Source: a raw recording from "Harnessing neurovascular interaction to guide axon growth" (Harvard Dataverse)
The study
The authors grow microvessels from human brain endothelial cells (hCMEC/D3, unlabelled) and GFP-labelled human brain pericytes in a collagen/hyaluronan hydrogel inside a microfluidic device, for work on spinal cord repair. No neurons or axons are described in this assay.

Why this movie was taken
It is one of many stage positions recorded in a barrier assay, with or without thrombin. 4-kDa FITC-dextran is perfused through the gel, outside the vessels. The file name indicates static culture (grown without flow), perfusion at 1 µL/min and no thrombin; day 5 per the paper. It is a single confocal plane, not a projection. Grey is 488 nm fluorescence, with GFP (bright cells) and dextran (diffuse) sharing one channel; dye-excluding cells or lumens would look dark. 61 frames, 59.9 s apart, 0 to 59.9 min; time 0 is frame 1 and perfusion onset is unrecorded. 0.82 µm/pixel; smoothed and shrunk to 768 px, fixed contrast, gamma 0.7. Not registered, so drift can move cells or take them out of the plane. An abrupt view change at frame 57 is an imaging artefact (inferred sample or focus shift). The field was not chosen for content and need not contain a lumen.

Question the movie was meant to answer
How does dextran fluorescence change over time in the gel and inside any microvessel lumens present?

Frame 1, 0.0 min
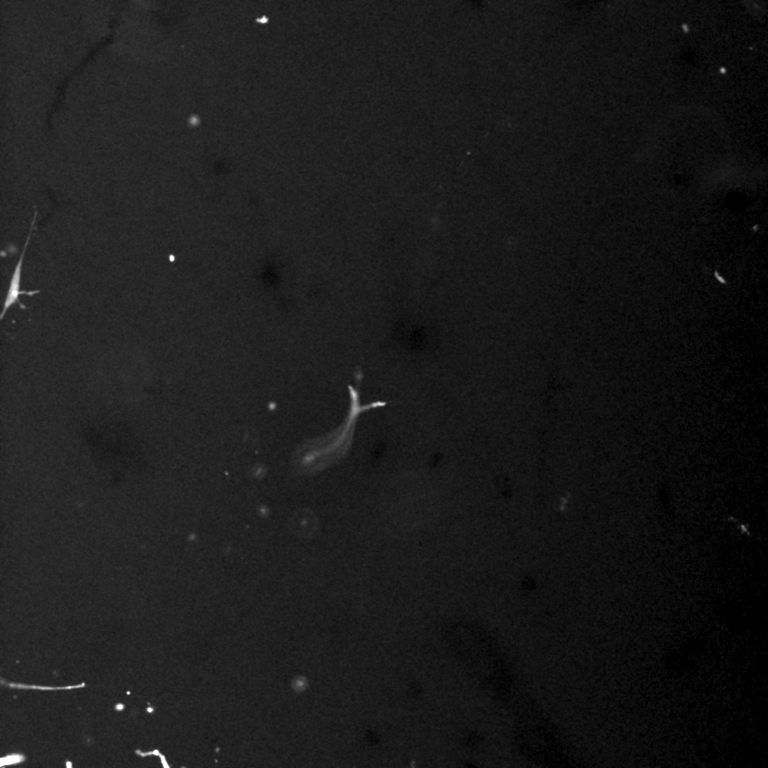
Human brain endothelial cells and pericytes share a soft collagen/hyaluronan gel, where the endothelial cells can assemble into tubes and the pericytes can settle along them. In brain capillaries, tight junctions between endothelial cells restrict passage between them, and pericytes help maintain that seal. Here the test runs from outside inward: 4-kDa dextran, small enough to diffuse readily through a hydrated gel, bathes the tissue, and an intact, closed lumen should stay darker than its surroundings while a leaky or open one fills.

The GFP-labelled pericytes are sparse and elongated. One spindle-shaped cell extends a long, tapering process and short side branches, and another forks at one end while its body lies partly out of the plane, a shape that fits cells spread in and gripping a 3D matrix. Small bright round bodies are probably cell fragments or rounded cells. The gel already has a faint diffuse signal, stronger on the side with more pericytes, so dextran may be arriving from there, although uneven illumination could produce the same slope. A thin dark strand and a broader, blurred dark band exclude this signal and may be unlabelled endothelial cords or vessels; the dark round spots may be single cells. One plane cannot yet show whether any of them encloses a lumen.

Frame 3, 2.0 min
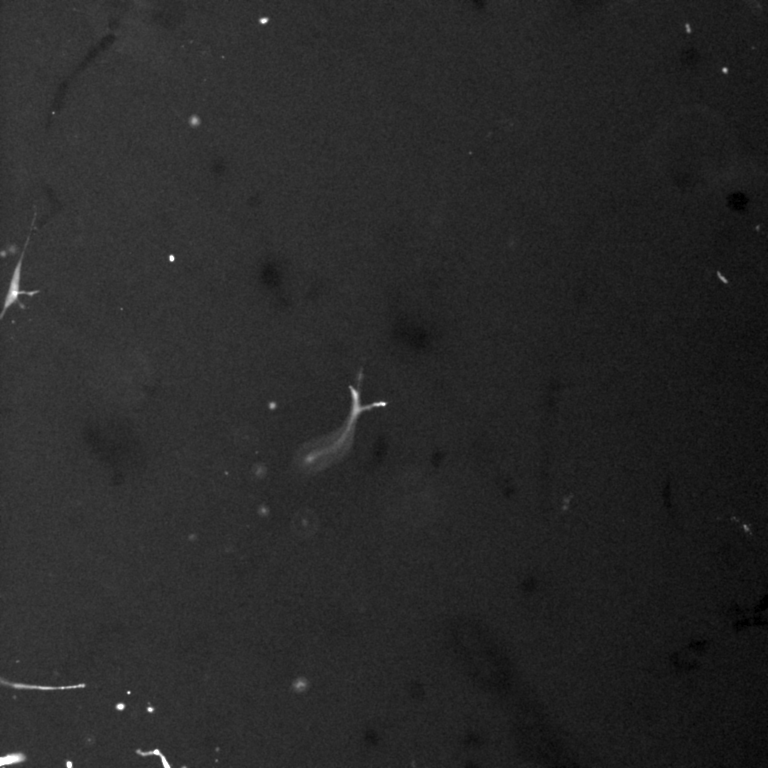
Dextran is spreading through the gel. The diffuse signal rises in both one-minute steps by a nearly equal amount across the field, very slightly more on the pericyte-rich side, and the nearly black far side turns grey. The far side gains most only relative to its low starting level. The pericytes keep their shape and brightness, so GFP does not explain the rise. Fixed uneven illumination would scale the rise like the starting slope, which it does not, although it may contribute to the slope that remains. The starting gradient therefore suggests dye entering from the pericyte-rich side. In water, a molecule this small diffuses roughly 150–200 µm in two minutes, and perfusion may add some flow.

As dextran surrounds them, dye-excluding bodies on the far side stand out, including ragged dark patches that are probably unlabelled cells or clusters. The thin strand and blurred band also remain darker than the gel, but cell bodies alone could exclude dye, so this does not yet demonstrate a sealed lumen. Objects on the far side shift outward by a micrometre or so while those on the near side barely move, perhaps because the soft gel is stretching under perfusion.

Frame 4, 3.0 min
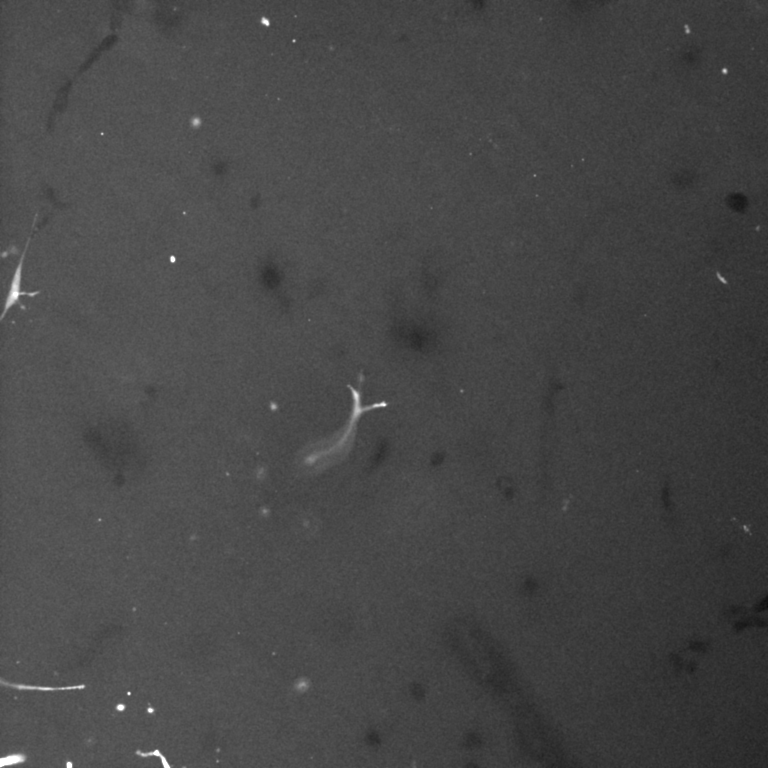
Dextran is still loading the gel, and suddenly much faster: this one minute adds four to five times as much signal as the minute before, everywhere in the field. The largest gain is in the gel on the pericyte-rich side and around the forked pericyte, so the difference between the two sides widens. That fits a supply whose concentration is climbing on the pericyte-rich side, but an even rise seen under uneven illumination could look similar. The near side now shifts outward too, by 1–2 µm, joining the earlier shift on the far side, as if a pulse of flow were pushing the soft gel; stage movement could do the same.

The pericytes keep their shape, with no sign of a response to the dye. Unlabelled bodies stand out because the gel brightens around them while they take up little dye. The thin strand now looks segmented, as expected of endothelial cells joined end to end. The broad band seems to have darker edges and a slightly paler core, which could be a vessel wall around some dye, or two parallel cords blurred together. New bright specks are probably particles or dye aggregates.

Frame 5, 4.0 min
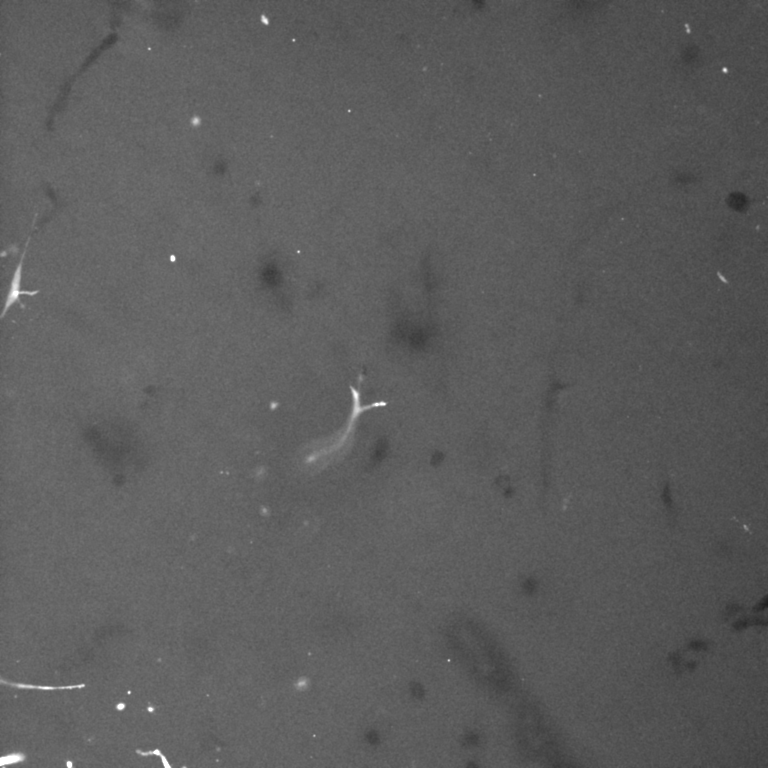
Dextran is still loading the gel quickly, and this minute's largest gain lies on the far side, between the band's rounded end and the ragged clusters. The gel there is catching up but remains dimmer than on the pericyte-rich side. The near side led the surge a minute earlier and the far side leads now, a lag that supports supply from the pericyte-rich side, although two one-minute steps are thin evidence.

The broad band now has two darker margins meeting around its near end, with a paler core. This looks more like a cell-lined tube than a solid cord. The core brightens along with the gel, which could mean dye is entering a lumen, but haze from dye above and below the plane could do the same. The ragged clusters also lighten, probably from that haze rather than uptake.

The thin strand looks smoother, so its earlier segmentation is weak evidence for cell joints. Some tiny specks vanish while others appear elsewhere, fitting mobile particles or detector noise rather than cells. The pericytes are unchanged.

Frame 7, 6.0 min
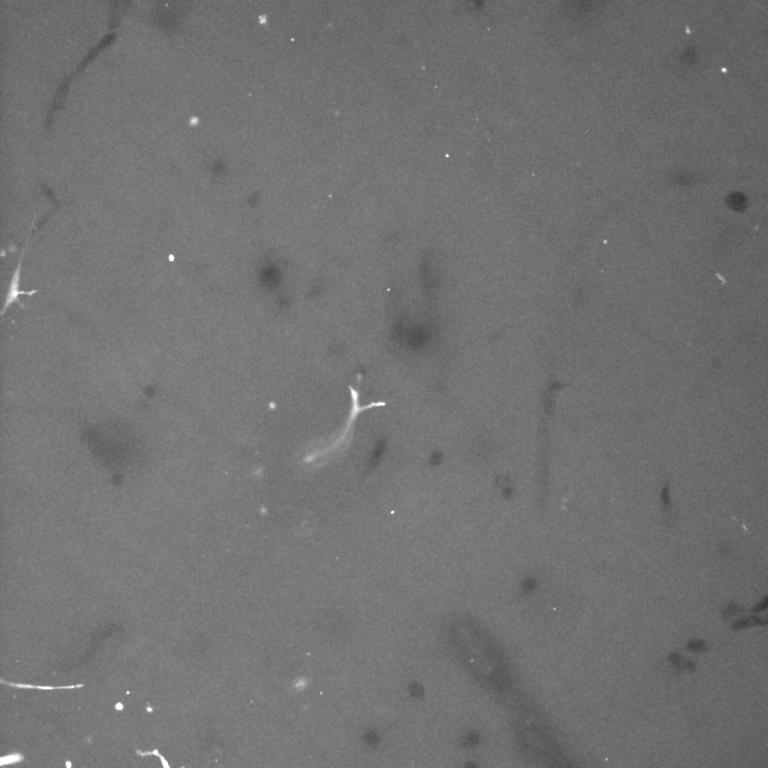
Dextran is still accumulating, but loading has slowed abruptly: the second of these two minutes adds only about a third as much as the first. The far side is still some 15% dimmer, so the concentration difference has not run down. A break this sharp fits a change in supply or flow better than a gel closing gradually on a constant supply. Cells on both sides also shift back by about a micrometre, undoing the earlier outward shift just as the surge ends. That fits a soft gel relaxing after a pulse of flow, although stage movement remains possible.

The broad band keeps darker margins around a paler core, and the core brightens in proportion to the gel. The band's narrower, darker waist, which shows no core, brightens in proportion too, so the rise can be out-of-plane haze and is no evidence that dye enters. Compact unlabelled bodies still exclude dye, as cells with intact membranes would.

The spindle-shaped pericyte's long process reaches a kinked dark strand, possibly a pericyte–endothelial contact, but overlap alone does not prove it. The pericytes keep their shape.

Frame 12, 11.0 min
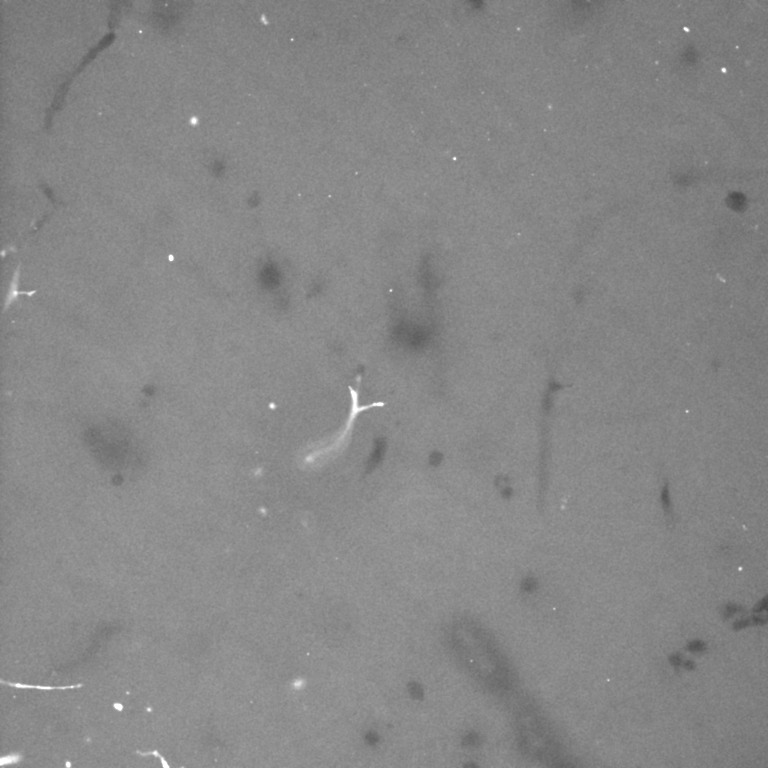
Dextran keeps accumulating in the gel, but in smaller, steady steps compared with the steep early loading. The far side has nearly caught up, as expected when concentration differences run down. What slope remains, slightly brighter in the lower-middle gel and darker toward the edges, may now owe more to uneven illumination than to a dye front.

The broad band keeps its darker margins, and its core again rises in proportion to the gel. So does the band's coreless waist, so this proportional rise says nothing either way about a seal; dye above and below the plane could produce it. Compact unlabelled cells continue to exclude dye.

The spindle-shaped pericyte's long process fades progressively and its upper part is lost from view, while the body and side branch stay in place. A slow focal shift is more likely than retraction, because several unlabelled bodies sharpen over the same interval; the brighter gel also lowers contrast. The kinked strand remains visible, so the suggested pericyte–endothelial contact looks less certain: the two may lie at different depths.

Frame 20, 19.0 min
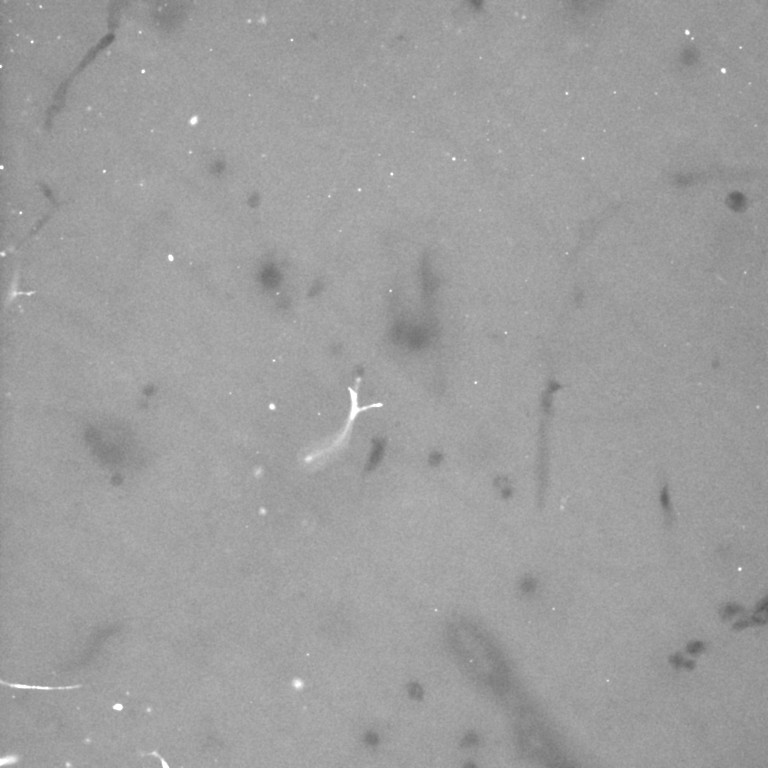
Dextran continues to load the gel, steadily and almost evenly. The diffuse signal rises by about a quarter over these eight minutes, in small steps with no visible front, and slightly more on the far side, so the gel is still well short of balance or is tracking a rising supply. The broad band's core brightens in proportion to the gel while its margins stay darker. The coreless waist of the band does the same, so the match does not show that dye has entered a lumen.

Bright specks multiply during these minutes, mostly on the near side and in the upper gel. Pericyte fragments are an unlikely source, since the specks keep arriving while the pericytes hold their outlines or merely lose focus; particles or dye aggregates carried in with the perfusion fit better.

The brighter gel outlines more unlabelled tissue. On the far side, a dark streak beside a round cell lengthens toward the edge, and a faint curved line leads toward the straight strand near mid-field, perhaps parts of a longer endothelial cord. Cells need not have grown here: better contrast and a slow focal shift would reveal them. The spindle-shaped pericyte's body now fades too, while its side branch stays sharp and in place, again favouring focus over retraction.

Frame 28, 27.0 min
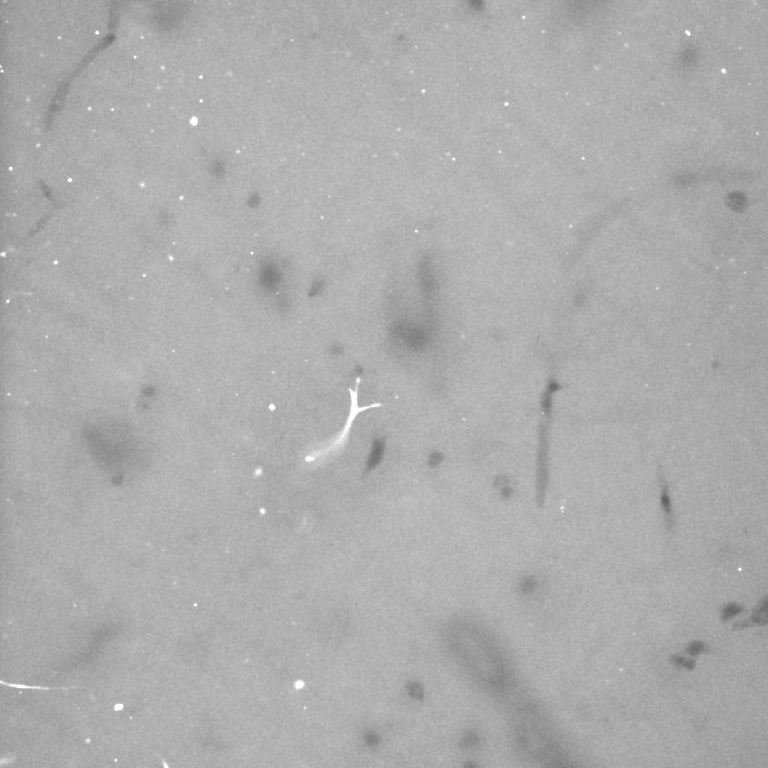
Dextran is still loading the gel, steadily and almost evenly: the signal gains about an eighth over these eight minutes. The upper far-side gel gains a little more, closing much of the remaining slope. The broad band's core rises with the gel, but its paler centre is slightly harder to tell from its margins. The band is probably leaving focus, so this adds nothing about its seal.

The spindle-shaped pericyte's body is now almost lost, leaving a thin side branch, and the pericytes near the adjacent corner dim too. Meanwhile the forked pericyte's blurred body brightens and sharpens in place, and the straight strand's edges sharpen. One cell entering focus as others leave it is what continued focal drift predicts, and retraction of several pericytes together would not explain it.

The shifting plane also reveals a small unlabelled cell with fine processes at both ends, as expected of a cell spread in matrix. The faint curved line now forms a clearer arc between the far-side streak and the straight strand, strengthening the idea of one endothelial cord crossing depths, although a continuous connection is not visible. Bright specks go on accumulating; those that move mostly head away from the pericyte-rich side, as particles carried by slow flow from there would.

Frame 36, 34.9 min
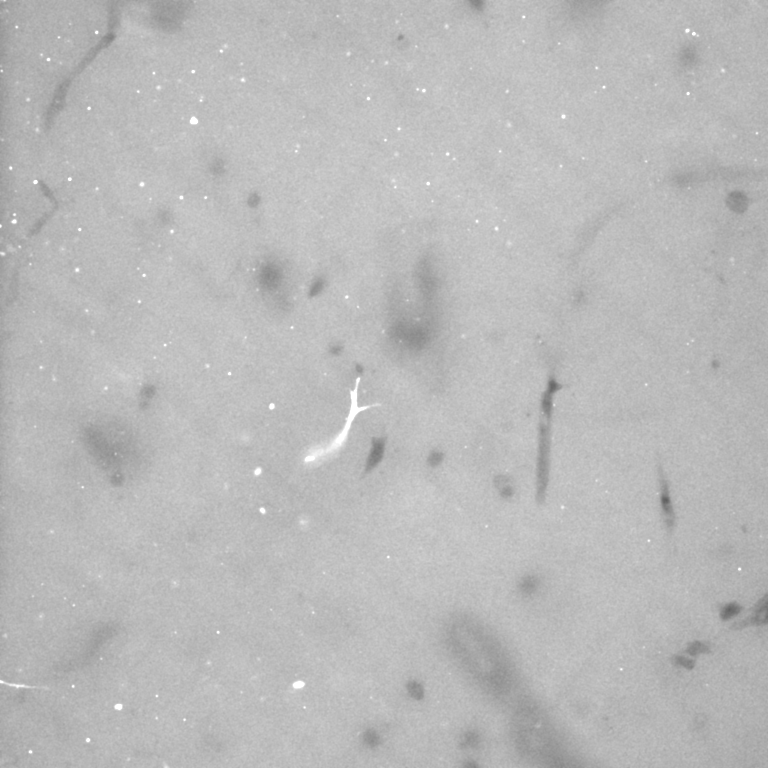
Dextran is still loading the gel, in small, nearly even increments that add about a tenth over these eight minutes. The far side gains slightly more than the gel beside the fading spindle-shaped pericyte, and no front crosses the field, so the supply is probably still creeping upward or the gel is still filling toward it. The broad band keeps darker margins around a paler core that rises in proportion to the gel, as the coreless waist does too, so its seal cannot be judged.

The spindle-shaped pericyte's last thin branch disappears, and a faint dark shadow emerges where its body lay, near the kinked strand. The shadow could be an endothelial cord beneath the pericyte, or the pericyte's own body excluding dye, so it does not settle the contact question. The forked pericyte's body comes into sharp focus while the side arm of its fork fades, and the kinked strand and the bipolar unlabelled cell's processes show better, again favouring focal drift over retraction or growth. Near the forked pericyte, a blurred U-shaped dark body shows two limbs around a paler middle, possibly a second tube end or simply clustered cells.

Bright specks keep accumulating, and more of the moving ones head away from the pericyte-rich side than toward it.

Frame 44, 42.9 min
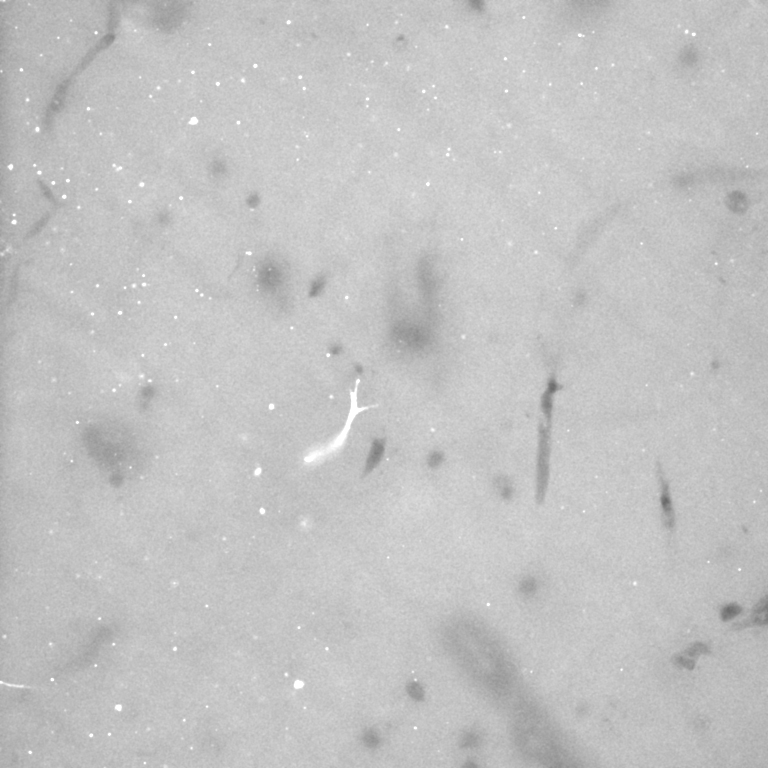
Dextran in the gel is approaching a plateau: the diffuse signal rises only 6–7% over these eight minutes, nearly evenly and with no front, and the steps shrink sharply toward the end. The supply and gel are probably close to balance. The broad band's core stays about as bright relative to the gel as before, its margins blurring slightly, so the band still gives no verdict on its seal.

Bright specks become more numerous throughout the gel, most densely on the pericyte-rich side. Just under half stay in one place for the whole eight minutes. Those that move mostly travel away from the pericyte-rich side, many by roughly 5–20 µm per minute. Particles or dye aggregates carried in by slow flow from that side, with many caught in the matrix, explain this better than pericyte fragments being shed.

Unlabelled cells keep excluding dye. Two neighbouring bodies near the far-side ragged clusters now look joined, and a fine dark process shows beside a round cell near mid-field. Focal drift could reveal both without any cell movement. The visible tip of the near-edge pericyte process shortens, and the side arm of the forked pericyte stays faint, probably for the same reason.

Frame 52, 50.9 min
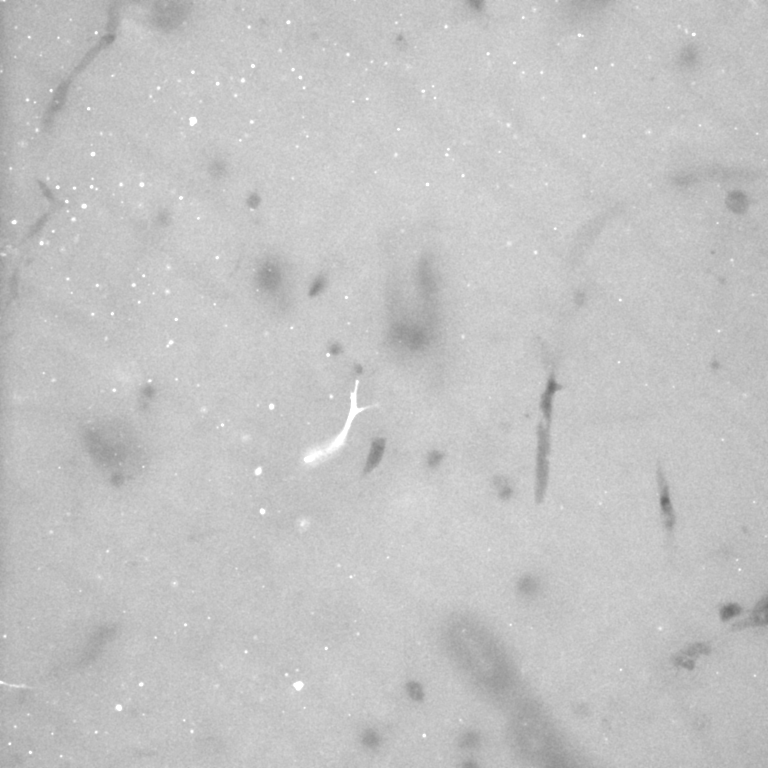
Dextran in the gel has levelled off: the diffuse signal edges up by only about 1%, all early in these eight minutes, with no front, so gel and supply are close to balance. The broad band's core stays about 15% darker than the gel, its margins about 18%, and the coreless waist about 25%, all unchanged. Constant proportions like these fit dye already inside a tube, or haze over an interior that contains none. Darkness is also a poor test of the barrier at this stage. Dextran of this size crosses cultured hCMEC/D3 layers at about 7 µm per minute even under barrier-strengthening conditions [PMC3623852]; at that rate a closed tube about 20 µm wide would largely fill within minutes even with its cell layer intact.

The U-shaped body keeps its two limbs, so a paired wall or two neighbouring cells both remain possible.

The forked pericyte stays in place and compact unlabelled cells still exclude dye, so neither shows a visible response to the perfusion. Bright specks stop increasing as the dye levels off, as expected if one supply brings both. Nearly half keep their places, while the moving ones still travel away from the pericyte-rich side, so flow through the gel continues.

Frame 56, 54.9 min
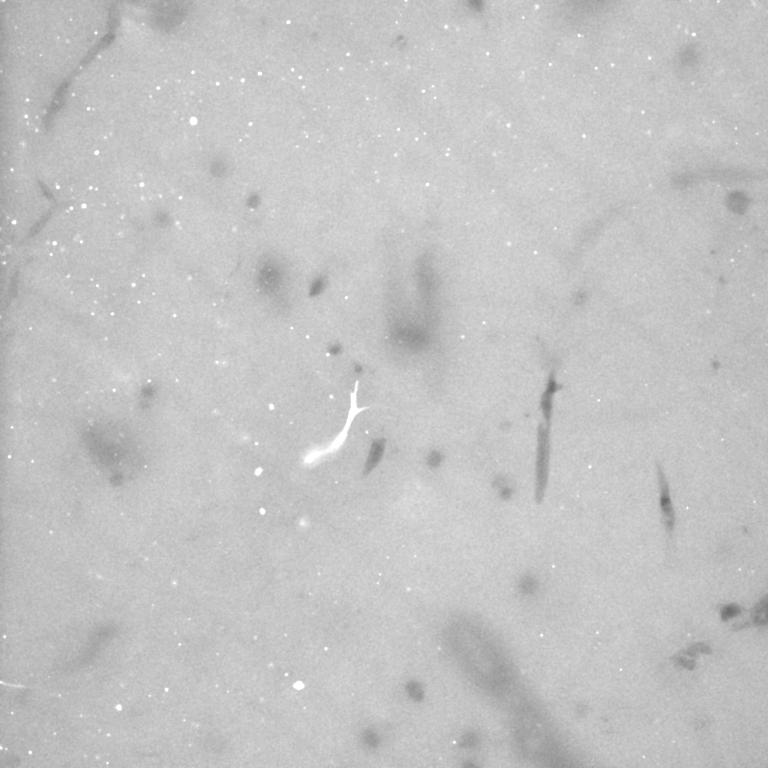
Dextran in the gel is at plateau: the diffuse signal does not change over these four minutes and no front crosses it, so supply and gel appear close to balance. The broad band's core also holds its brightness relative to the gel. Dye already inside an open or permeable tube would look this way, but so would an interior without dye under steady out-of-plane haze, so waiting longer adds little to the verdict.

About half of the bright specks keep their places throughout, beside the kinked strand and elsewhere alike, so trapping is a property of the gel rather than of that strand. One creeps about 10 µm through the gel in two minutes, away from the near edge, and then stops, as a particle catching in the matrix might. Most other moving specks head the same way, so flow from the pericyte-rich side continues although the dye level is steady.

The faint arc remains near the far-side streak, consistent with one cord crossing depths, although a gap remains. The forked pericyte and compact unlabelled cells keep their shape and position, with no visible response to an hour of dye.

